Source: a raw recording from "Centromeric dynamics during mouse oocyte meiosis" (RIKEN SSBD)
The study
A collection of confocal time-lapses of mouse oocytes on SUMO, PIAS ligases (SUMO E3 ligases), Sgo2 and PP2A at centromeres, and on centromeric cohesion. Rec8 is a meiotic cohesin subunit that separase can cut; CENP-C is a kinetochore protein.

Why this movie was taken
It is one of several raw recordings of oocytes with dominant-negative PIAS tethered to kinetochores through a Rec8 fragment, either cleavable or, as here by its name, non-cleavable (nc). It was not chosen for what it shows. Left panel: fluorescence, maximum projection of 10 planes 2.6 µm apart; green is mNeonGreen on the PIAS(dn)-Rec8f(nc)-CENP-C fusion, magenta is H2B-mCherry (chromosomes). Right panel: transmitted light, middle plane only. 161 frames about 5.86 min apart, 0 to 937.1 min; 0.119 µm per pixel, 30 µm field. The stage at the first frame and any treatment times are not recorded. Projection hides depth, and only part of the oocyte is in view. Whole-field jumps are probably microscope re-centring. Images are smoothed, gamma 0.8, with fixed contrast per channel; a weak channel may show mostly background. Bleaching is uncorrected.

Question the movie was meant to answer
No question is stated; probably, where is the tethered fusion detectable over time, and how do the chromosomes behave in its presence when the Rec8 fragment is non-cleavable?

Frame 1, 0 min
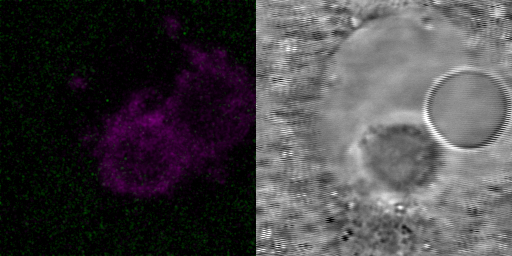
This mouse oocyte is still in prophase I arrest, before germinal vesicle breakdown. Transmitted light shows the smooth, rounded germinal vesicle, roughly 25 µm across and partly outside the field, bounded by granular cytoplasm. Inside lie two spheres about 9 to 10 µm wide, probably nucleoli, one sharp and one apparently out of focus. H2B-mCherry marks diffuse, uncondensed chromatin sheathing both, resembling the surrounded-nucleolus state that in other work accompanies meiotic competence. Two small outlying patches may be separate chromatin clumps.

Normally, resumption brings envelope breakdown, bivalent condensation and spindle assembly. At anaphase I, separase cuts arm Rec8 so homologues part, while Sgo2 and PP2A protect centromeric Rec8, keeping sister chromatids paired until meiosis II.

CENP-C should anchor dominant-negative PIAS at kinetochores, presumably opposing local SUMO ligase activity. A cleavable Rec8 linker would free PIAS when separase acts; this non-cleavable one should hold it there through and beyond anaphase I. The experiment thus probably asks how lasting PIAS interference affects chromosomes and cohesion.

No centromeric mNeonGreen foci are yet distinguishable. The speckle is mostly background, weaker over the nucleus than the cytoplasm, so the fusion is probably scarce, perhaps still being translated, though undetectable is not absent.

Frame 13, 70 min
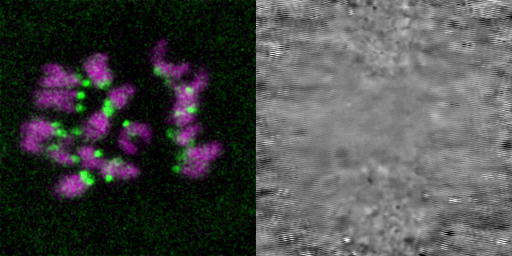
The oocyte has resumed meiosis. Germinal vesicle breakdown falls between 35 and 41 min: the nuclear boundary and both nucleoli are clear at 35 min, but by 41 min both have gone from the imaged plane, leaving at most a faint nucleolar outline at 47 min. Rising CDK1 activity probably drives both.

H2B-marked chromatin was already becoming clumpier at 35 min, then compacted quickly. By 59 to 70 min separate chromosome bodies, probably bivalents, are resolved, one ring-shaped at 59 min as if joined by chiasmata.

The PIAS(dn) fusion is barely detectable on the chromatin at 41 min, forms discrete foci at 47 min and is brighter at 70 min. Many foci sit at chromosome tips, as expected for telocentric mouse centromeres, and face the cluster's interior, perhaps toward microtubules of a forming, unlabelled spindle. This looks like early prometaphase I.

Loading so soon after breakdown suggests the envelope had kept the fusion out, or that kinetochores became receptive on M-phase entry; scarcity, my earlier suggestion, now seems less likely as the sole reason. Linker cleavage is not yet tested.

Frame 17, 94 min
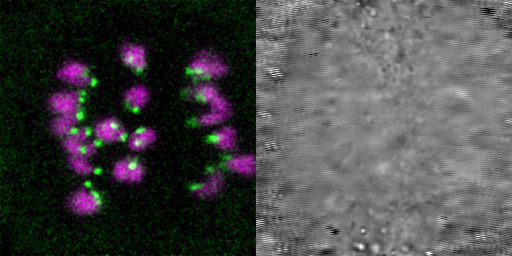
The oocyte is still in early prometaphase I. Its bivalents are shortening and separating from one another while their centromeres keep facing inward. H2B-marked arms that were elongated or tangled at 70 min are mostly compact, individual bodies by 94 min, probably through continued condensin-driven compaction. The ring-like bivalent closes into a small body with two PIAS(dn) foci, perhaps the centromeres of its two homologues.

The chromosomes now flank an open interior, with the foci of opposite sides facing each other and the arms outside. Chromosomes between them carry foci over their chromatin, as expected if some lie above or below a central space in the projection. In other mouse oocytes, chromosomes spread this way over a microtubule ball before it becomes bipolar. Inward-facing centromeres could also be inherited from clustering around the nucleoli.

Many bivalents have neighbouring foci on one side rather than at opposite ends, so stable bi-orientation looks unlikely yet. The fusion remains at centromeres, but without anaphase its linker is untested.

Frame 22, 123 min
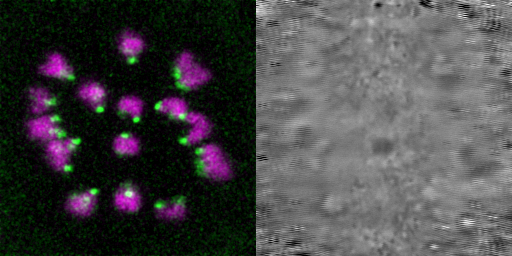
The bivalents are spreading and individualising over a roughly spherical surface, so the oocyte is progressing through early prometaphase I without yet aligning its chromosomes. The two crowded flanks seen at 94 min loosen into a rounder ring about 23 to 25 µm across its outer edge. One bivalent beside the left-hand group moves clear between 100 and 105 min, roughly 2 µm relative to its neighbours, and the others drift more gradually.

Nearly every bivalent on the ring keeps its arms outward and its PIAS(dn) foci inward. That persistence through rearrangement makes simple inheritance from nucleolar clustering a weaker explanation, and favours centromeres engaging a central microtubule ball whose forces push the arms outward. In other mouse oocytes, such spreading precedes a chromosome belt around the elongating spindle. This ring could be an early belt seen end-on, or merely a shell flattened by projection, with the few inner bivalents above or below.

Most paired foci still share one side, so bi-orientation remains unlikely. The fusion stays centromeric and does not visibly prevent individualisation.

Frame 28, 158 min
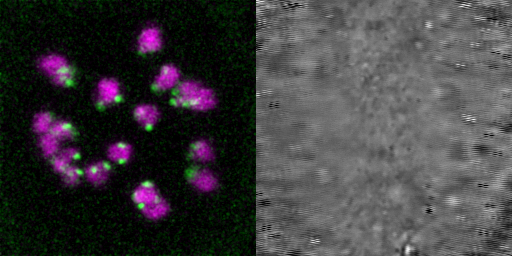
The oocyte remains in prometaphase I, and its bivalents are regrouping around the still-open interior instead of forming a plate. Over about 20 minutes a curved bivalent on one flank moves up to join its neighbours, leaving a gap beside the lower pair. On the opposite side, a bivalent closes in on the long flank group. Moves of a few micrometres over tens of minutes fit microtubule and motor forces, but the spindle is unlabelled.

Some bivalents also reorient. An inner one, with a single obvious PIAS(dn) focus on one side at 123 min, shows two on roughly opposite sides, nearly 2 µm apart, from 141 min onward. This may be rotation or an early attempt at bi-orientation; most outer bivalents keep their foci inward, and the pairs share no common axis. Two inner bivalents that nearly vanish at 152 min return by 158 min, so they probably left the imaged depth briefly. The fusion stays centromeric, with no anaphase yet.

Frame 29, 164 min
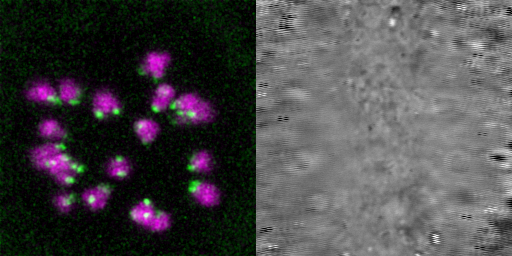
The bivalents are still being pulled about individually in prometaphase I, and the outer groups have loosened again, so the regrouping at 158 min was not a lasting step toward a plate. After allowing for a shared drift of the field, two bivalents at the end of the flank group move 1 to 1.5 µm away from it, another separates at its opposite end, and the outermost bivalent moves about 1 µm inward. An elongated mass on the same side resolves into two bodies about 3 µm apart, each with its own PIAS(dn) foci. These are probably two bivalents that overlapped in projection, rather than homologues parting early: only about 15 bodies are distinct, fewer than the 20 bivalents expected.

Moves this uneven within 6 minutes suggest separate microtubule or motor forces on each bivalent. Most foci still face inward; one inner bivalent keeps its two foci on opposite sides, while a neighbour has both on one side. Stable bi-orientation is therefore not general, and the linker remains untested.

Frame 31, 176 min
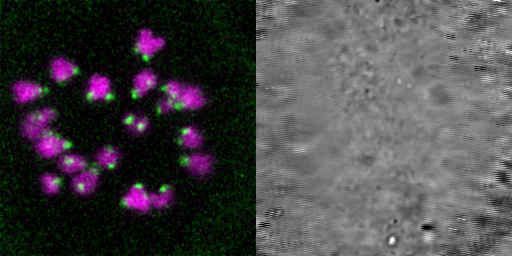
The oocyte is still in prometaphase I, with bivalents individualising within the open ring but not congressing. Beyond the shared drift, the two outermost bivalents on one flank part from about 3.3 to nearly 5 µm. The crowded group beside them unfolds into a chain at 170 min, and by 176 min its innermost member has moved 1.5 to 2 µm toward the interior. About 17 or 18 bodies can now be told apart, closer to the expected 20 bivalents and still consistent with overlap rather than early homologue separation.

One inner bivalent keeps two bright PIAS(dn) foci but loses most of its H2B signal by 176 min. Its arms have probably left the imaged depth while its centromeres remain inside, as expected if arms also point outward along the viewing axis; stretching is less likely. Another inner bivalent retains opposed foci about 2 µm apart, yet most others still point theirs inward, so general bi-orientation remains unlikely.

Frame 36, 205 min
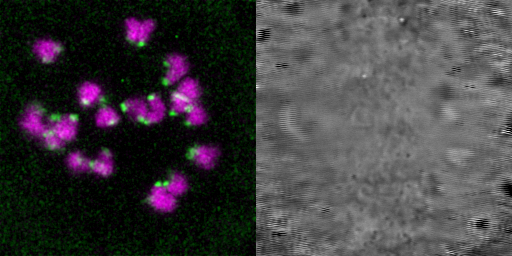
The oocyte is still in prometaphase I, but several bivalents are now gathering across the formerly open interior, so the ring is giving way to a broken band. The lower inner bivalent closes from about 8 to 3.4 µm of a neighbour, one right-flank bivalent joins the chain beside it between 193 and 199 min, and the left flank compacts. This may be early congression as the unlabelled spindle elongates, or a shell seen from a changing angle.

One inner bivalent keeps its PIAS(dn) foci on opposite sides while their separation grows from about 1.5 to 2.7 µm. It may be coming under bipolar tension, or rotating into view. Its H2B signal returned by 182 min, supporting the idea that its arms had only left the imaged depth.

Alignment is far from general: the outermost bivalent moves about 2 µm further from its inner neighbour, and peripheral foci mostly still face inward. There is no sign of anaphase.

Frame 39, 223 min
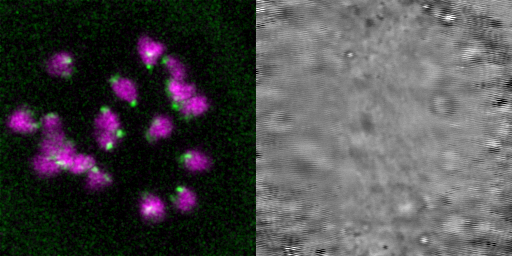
The oocyte is still in prometaphase I, and the band that seemed to form across its interior has broken up, so the early congression suggested at 205 min was not sustained. Two central bivalents part steadily, from about 2 to 6 µm. Each carries its own PIAS(dn) foci, so these are whole bivalents separating, not homologues in anaphase. Two others close from about 3.5 µm and overlap as one elongated body with at least three foci, which is probably crossing in projection.

The upper of the parted bivalents is the best candidate for bi-orientation: by 223 min it is elongated, with foci at opposite ends about 3.6 µm apart. That distance dips at 217 min, so rotation or intermittent tension could both explain it.

The left flank merges with the lower pair into a chain as its outermost member moves away, and the topmost bivalent approaches the right flank. Many peripheral foci still face inward, so attachments are probably still being exchanged without a common spindle axis.

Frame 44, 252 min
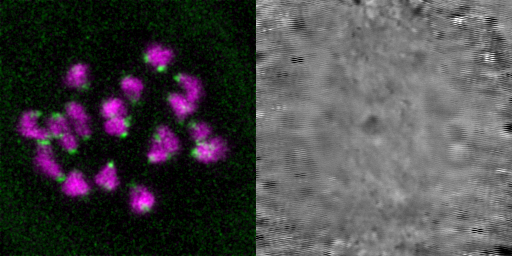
The oocyte is still in prometaphase I, with bivalents exchanging positions and orientations instead of holding a plate. The leading bi-orientation candidate keeps its PIAS(dn) foci at opposite ends, 3.1 to 3.6 µm apart on a similar axis, through 246 min. That steadiness fits bipolar tension better than intermittent pulling, but by 252 min the bivalent looks rounder and its foci are faint, so it has tilted, partly left the imaged depth or lost tension.

A lower-right bivalent stretches, with foci at both ends, to nearly 4 µm apart by 240 min as it moves away from its lowest neighbour. It probably then joins an inner bivalent. The three-focus body seen at 223 min resolves into two bivalents by 228 min, confirming overlap.

The left flank opens from a crowded chain into an arc, making roughly 18 to 20 bodies distinguishable, as expected for intact bivalents. Opposed foci therefore appear on single bivalents without a shared axis, and the linker remains untested.

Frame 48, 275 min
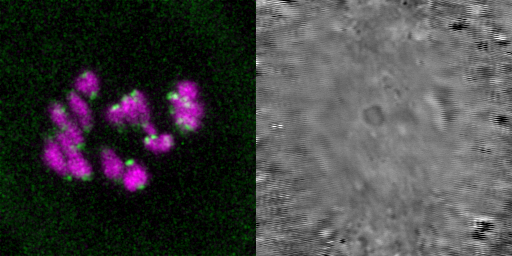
The oocyte's bivalents now come under bipolar tension on a common axis, the clearest sign so far that its unlabelled spindle is bipolar. By 264 to 269 min several bivalents on the left flank, in the interior and at the lower edge are elongated along similar oblique axes, with PIAS(dn) foci at opposite ends. One interior bivalent, resolved at 258 min from an overlapping pair, slims as its foci separate from about 4.2 to 4.7 µm. H2B stays continuous between them, so chiasmata and arm cohesion are probably resisting opposite pulls rather than failing. This updates the 252 min view that no axis was shared.

The chromosome set also contracts, from roughly 25 to 19 µm across, as the topmost bivalent drops into the right group by 269 min. That fits congression, but several groups remain apart without a plate. At 275 min overlap, tilt or lost depth obscures many pairs, including the slender one, so lasting bi-orientation is unproven. The fusion has not prevented this stretching.

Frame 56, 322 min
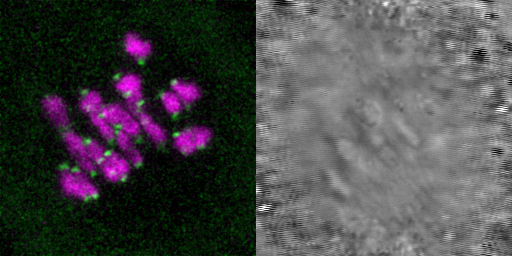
Bi-orientation is now spreading through the set, so the oocyte is in late prometaphase I with a well-developed bipolar spindle. From 293 min onward, many bivalents lie nearly parallel, drawn out to about 4.5 to 5 µm with PIAS(dn) foci at opposite ends. The shared axis persists through 322 min, even though individuals shift and overlap. That resolves the doubt at 275 min about lasting alignment, at least for the set. H2B remains continuous between the ends, so chiasmata and arm cohesion are still resisting the pull. Transmitted light shows parallel oblique bodies, probably the bivalents crossing its plane.

Congression lags behind: bivalents remain staggered along the axis, some almost end to end at 305 min, and the topmost one moves about 1 µm further from its nearest neighbour between 316 and 322 min. The lowest mass shows two foci at each end, either resolved sister centromeres or two overlapping bivalents. The fusion therefore permits bi-orientation, while its linker remains untested.

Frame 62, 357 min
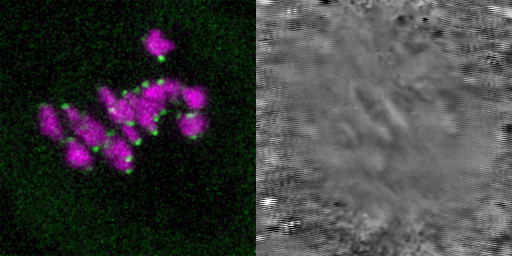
The oocyte is still in late prometaphase I, but part of the chromosome set is now assembling into a plate across the spindle axis. At 328 to 334 min several rounded bivalents still sit toward the ends of the group. From 346 min on most close toward the middle, and by 357 min the central cluster carries a row of PIAS(dn) foci along each face, roughly 4 to 5 µm apart. H2B is unbroken between the rows, so this looks like bi-oriented homologues still held by chiasmata, not anaphase.

Congression is uneven: the flanks remain staggered, two right-hand bivalents trail, and the group around 351 min is bent rather than flat. The topmost bivalent nears the group by 346 min, yet at 357 min an isolated one lies about 5 µm away, its visible focus facing the plate. It has either lost its place, through unstable attachment, or re-entered the imaged depth.

Centromeric PIAS(dn) therefore does not block local alignment; complete alignment remains unproven, and the linker untested.

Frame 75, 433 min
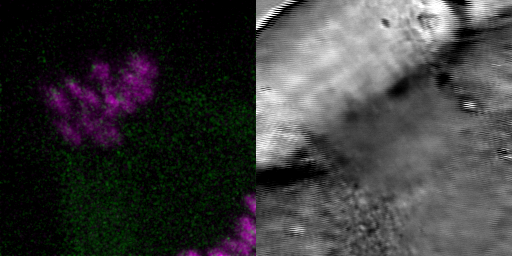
The oocyte enters anaphase I between 422 and 428 min, parting its homologues before its plate is fully ordered. Until then congression continues. The isolated bivalent stays about 5 µm from the group for roughly 40 minutes. By 369 to 381 min it carries PIAS(dn) foci at roughly opposite ends, so it is probably attached to both poles but displaced from the plate; it joins the right flank between 410 and 422 min. The far-left bivalent joins by 398 min, and the set narrows from about 20 to 18 µm, still in staggered tiers at 422 min.

At 428 min the set has split along the axis of the stretched bivalents into two tiers roughly 8 µm apart, now about 30 bodies, as expected when separase cuts arm cohesin and bivalents resolve into dyads. Two chains at the flanks still span the gap, probably homologues parting late. Several foci lead the inner tier toward its pole. By 433 min the two sets are at least 23 µm apart, and the outer one lies at the oocyte's edge, apparently moving into the forming first polar body.

That outer set is dim in H2B as well as PIAS(dn), probably because it is out of focus, so its faint foci do not show release of the fusion. The linker now faces active separase for the first time.

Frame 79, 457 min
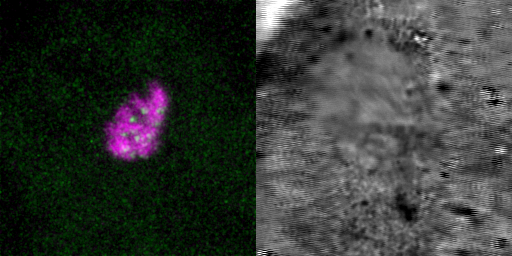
The oocyte completes anaphase I and passes into telophase I, keeping one chromosome set and sending the other outward. At 439 min the sets lie at least 29 µm apart, the dim outer one beyond the granular cytoplasm's edge where the first polar body is probably forming. By 445 min it has left the field, which follows the retained set.

The retained set then shortens from about 13 to 10.5 µm by 457 min, while individual bodies merge and the H2B signal becomes denser. This clustering fits telophase, when chromosomes gather near the inner pole. The smooth, faintly streaked, granule-poor zone beside the set, toward the oocyte's edge, is probably the central spindle left between the two sets.

PIAS(dn) foci are clear again on the retained set, although dimmer than before anaphase, and scattered over the mass. Separase must have acted by now, so their persistence fits an uncut linker. It is not proof, because oocytes with the cleavable version also keep foci after anaphase I; remaining or newly bound fusion could explain that.

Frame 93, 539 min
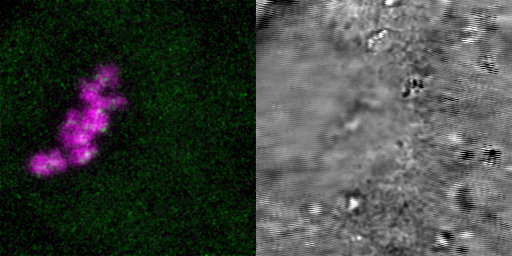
The oocyte has left meiosis I and is now entering meiosis II. From 469 to 510 min the retained chromosomes form a dense rod, about 9 by 5 µm by 498 min, as expected in the brief interkinesis between divisions. PIAS(dn) foci lie mainly along its face away from the cell edge, because centromeres led toward the inner pole while arms trailed. H2B signal at the field's corner at 510 min fits the first polar body set.

The rod lengthens and thins by 527 min, then loosens into lumpy bodies spread over about 16 µm by 539 min, probably entering prometaphase II on a reorganising spindle. This is nearly two hours after anaphase I onset; in other mouse oocytes, anaphase to interkinesis and interkinesis itself take about 40 min each (PMC6680117).

The fusion remains centromeric. That fits an uncut linker but is weak evidence, since oocytes carrying the cleavable version also keep foci at this stage. Overlap hides whether sisters remain paired.

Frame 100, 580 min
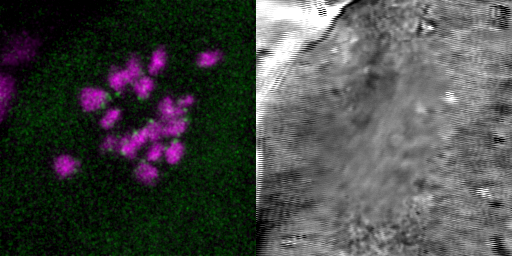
The oocyte is probably in prometaphase II: its chromosomes have individualised and scattered instead of forming a plate. The lumpy band opens into separate bodies by 562 min, spanning about 27 µm, then draws back to about 21 µm by 580 min around an open interior. Several peripheral bodies carry PIAS(dn) foci on their inward side, as in early prometaphase I, so microtubules of an unlabelled, still-organising spindle may be gathering centromeres while arms trail outward.

About 17 bodies can be told apart at 568 min. That fits 20 dyads with overlap better than 40 fully separated sisters, although a few split pairs could be hidden. The farthest body lies about 15 µm from the set's centre at 562 min, matching the maximum reported for prometaphase II in normal mouse oocytes (PMC6680117), so the scatter alone is not evidence of a defect.

A diffuse H2B mass beyond the oocyte's edge supports first polar body formation. Faint centromeric foci persist, which is compatible with an uncut linker but does not test it.

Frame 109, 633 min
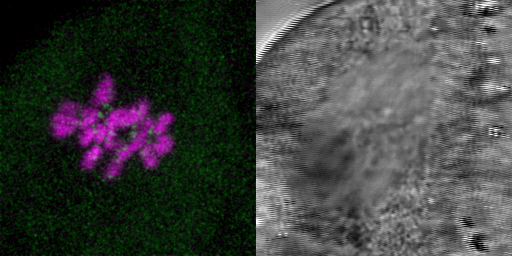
The oocyte is now congressing its chromosomes, moving from scattered prometaphase II toward a metaphase II plate. The set shrinks from roughly 23 µm across at 580 min to about 15 µm by 609 min. In that time the outlier on the side away from the cortex merges with the main cluster by 597 min, and the one nearest the cortex joins by 609 min. Further change is mainly ordering: an oblique, staggered band persists to 633 min, with many elongated bodies lying nearly parallel across it.

Transmitted light shows smooth, faintly streaked zones on both sides of the band, probably spindle halves excluding organelles, and their streaks run roughly across it. A bipolar spindle has therefore probably formed. PIAS(dn) foci are weak but lie largely inside the band while arms project outward, as expected when dyad centromeres reach the equator.

Wide early scattering was thus recoverable, and tethered PIAS(dn) does not block congression. Sister pairing remains unresolved, and there is no sign of anaphase II. The polar body's H2B leaves view only through field drift.

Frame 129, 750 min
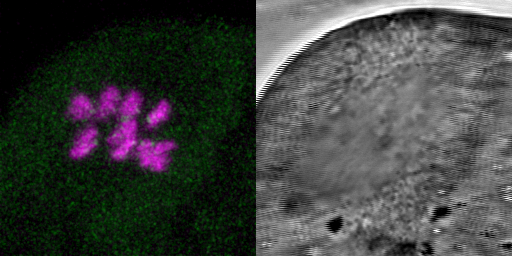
The oocyte is still in meiosis II with a bipolar spindle, but it does not consolidate the plate that seemed to be forming at 633 min. Transmitted light now shows the spindle as a smooth, streaked zone about 20 to 25 µm long beneath the cortex. From 674 to 732 min the H2B-marked band lies roughly across it, while single bodies sit off the band: one toward one end by 674 min, and by 732 min another about 4 µm out on the opposite side. By 750 min the band has opened into two loose tiers, with fewer bodies visible, so some overlap or lie outside the imaged depth.

In other mouse oocytes, metaphase II arrest holds a tight plate. Unstable attachments or early sister separation could explain this scatter; anaphase II is less likely without two coherent sets moving poleward. PIAS(dn) foci are now barely detectable, through bleaching, depth or real loss, so neither sister pairing nor retention of the fusion can be judged.

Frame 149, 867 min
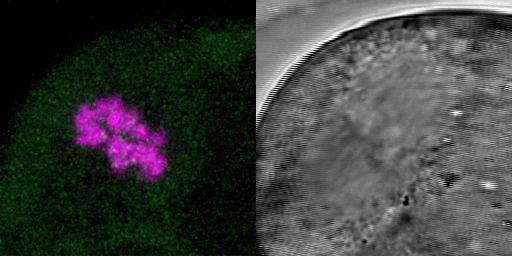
The oocyte regathers its meiosis II chromosomes into a band across the spindle, so the scatter at 750 min was neither anaphase II nor a permanent loss of alignment. Until about 826 min the H2B-marked bodies keep rearranging: the set opens again at 767 and 808 min, with one body isolated on the left flank, about 4 µm from its neighbour. That flank is linked to the group by 826 min, and the set then tightens by 867 min into an oblique band about 13 by 7 µm. The smooth, streaked spindle zone extends on both sides, roughly perpendicular to it.

Repeated correction of unstable attachments probably explains this slow congression, which has now taken over five hours; in other mouse oocytes it takes about 70 min (PMC6680117). Recovery makes wholesale sister separation less likely, though a few split dyads could be hidden. A narrow gap divides part of the band, but no two sets move poleward.

Weak PIAS(dn) foci reappear within the chromosomes, notably at 767 and 808 min, so some fusion probably persists. Similar weak foci in oocytes with the cleavable version mean that this does not show whether the linker stayed intact.

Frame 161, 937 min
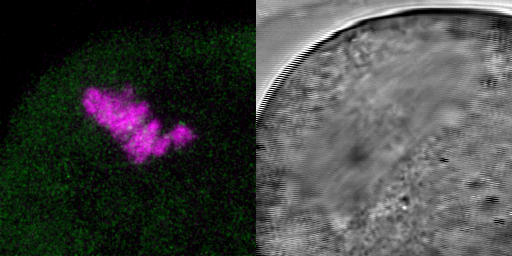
The oocyte is settling into a metaphase II-like state, with its chromosomes pressed into a better-ordered plate, but one chromosome still fails to stay there. The H2B-marked band frays at 879 to 890 min, thins to about 5.5 µm by 902 min, loosens briefly near 920 min, and by 937 min is again about 11 by 5 µm apart from the displaced body, against 6 to 7 µm thick at 867 min. Tilt may contribute, but the band still lies across a long, streaked spindle zone beneath the cortex.

One chromosome body protrudes from the band's inner end by 925 min, is separate about 4 µm from its neighbours at 931 min and remains out at 937 min, displaced toward one pole. Unstable attachment is a likely cause; a single separated sister is possible. No coherent sets move poleward, so the recording ends without anaphase II, as expected under the cytostatic arrest known from other oocytes.

Weak PIAS(dn) foci persist among the chromosomes. Because oocytes with the cleavable version retain weak foci too, these do not show that the linker survived, and one late-aligning chromosome in one oocyte cannot be attributed to the fusion.

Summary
Meiotic spindles must bi-orient bivalents, then dyads, while cohesin holds their parts together. The oocyte began in prophase I, its chromatin sheathing the nucleoli, and broke down its germinal vesicle between 35 and 41 min. PIAS(dn) then marked centromeres as bivalents condensed and spread over a sphere, mostly with centromeres inward, probably around a microtubule ball (164 min). Individual bivalents repeatedly changed position and orientation before a shared stretch axis appeared around 264 to 275 min and persisted from 293 min, implying a bipolar spindle. Congression remained staggered until 422 min.

Anaphase I began between 422 and 428 min, before the plate was fully ordered: two tiers about 8 µm apart at 428 min became sets at least 23 µm apart at 433 min and 29 µm at 439 min, the outer one probably entering the first polar body. The retained set compacted into a rod with mainly one-sided foci by 469 to 510 min, loosened by 539 min, scattered by 562 min and congressed, then repeatedly lost and regained order. By 937 min it formed a metaphase II-like band with one displaced chromosome and no visible anaphase II.

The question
The movie answers this partly. The fusion is detectable at centromeres from 47 min, clearly throughout prometaphase I (164, 275 min), still after anaphase I (445, 510, 539 min), and only weakly later (767, 808, 937 min). Its foci fade gradually before anaphase I, then lose about a third of their contrast across it. Persistence fits an uncut linker but does not demonstrate it: two oocytes of the dataset with the cleavable linker also keep foci into meiosis II, with a similar or larger drop. Remaining or newly bound fusion may explain that.

In its presence, chromosomes condense, bi-orient (293 to 322 min), segregate (428 to 439 min), and form an imperfect meiosis II band (867, 937 min). No defect can be attributed to the fusion from this oocyte. Sister cohesion is unresolved, although other work finds PIAS needed to maintain pericentromeric cohesin after anaphase I (PMC12436617).

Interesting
1. The oocyte takes about six hours, from 539 to about 902 min, to gather its meiosis II chromosomes into a thin band, against 70 ± 20 min in other mouse oocytes (PMC6680117). The early scatter, reaching about 15 µm from the centre, is within the reported range. One cleavable-linker oocyte aligned within about 2.5 hours, but another stayed loose nearly as long as this one, so unstable attachments, weakened cohesion or imaging stress all remain possible. I am confident of the delay, not its cause. Untethered controls, sister-kinetochore tracking and chromosome spreads would distinguish these.

2. The fusion's foci weaken relative to chromatin while a diffuse, uneven mNeonGreen-channel haze grows in the cytoplasm. The haze also grows with the cleavable linker, so it is no specific sign of release; bleaching, continued translation, autofluorescence or more cytoplasm in the stack could contribute. My confidence in any release is low. Uninjected oocytes, FRAP, and separate tags on the PIAS and CENP-C ends would test it.

3. Bivalents keep centromeres inward for more than an hour before bi-orienting, and some stretch transiently before the set shares an axis. Early attachments may therefore form before stable bipolarity. I am moderately confident of the geometry. Labelling microtubules and poles, with cold-stable attachment assays, would test it.

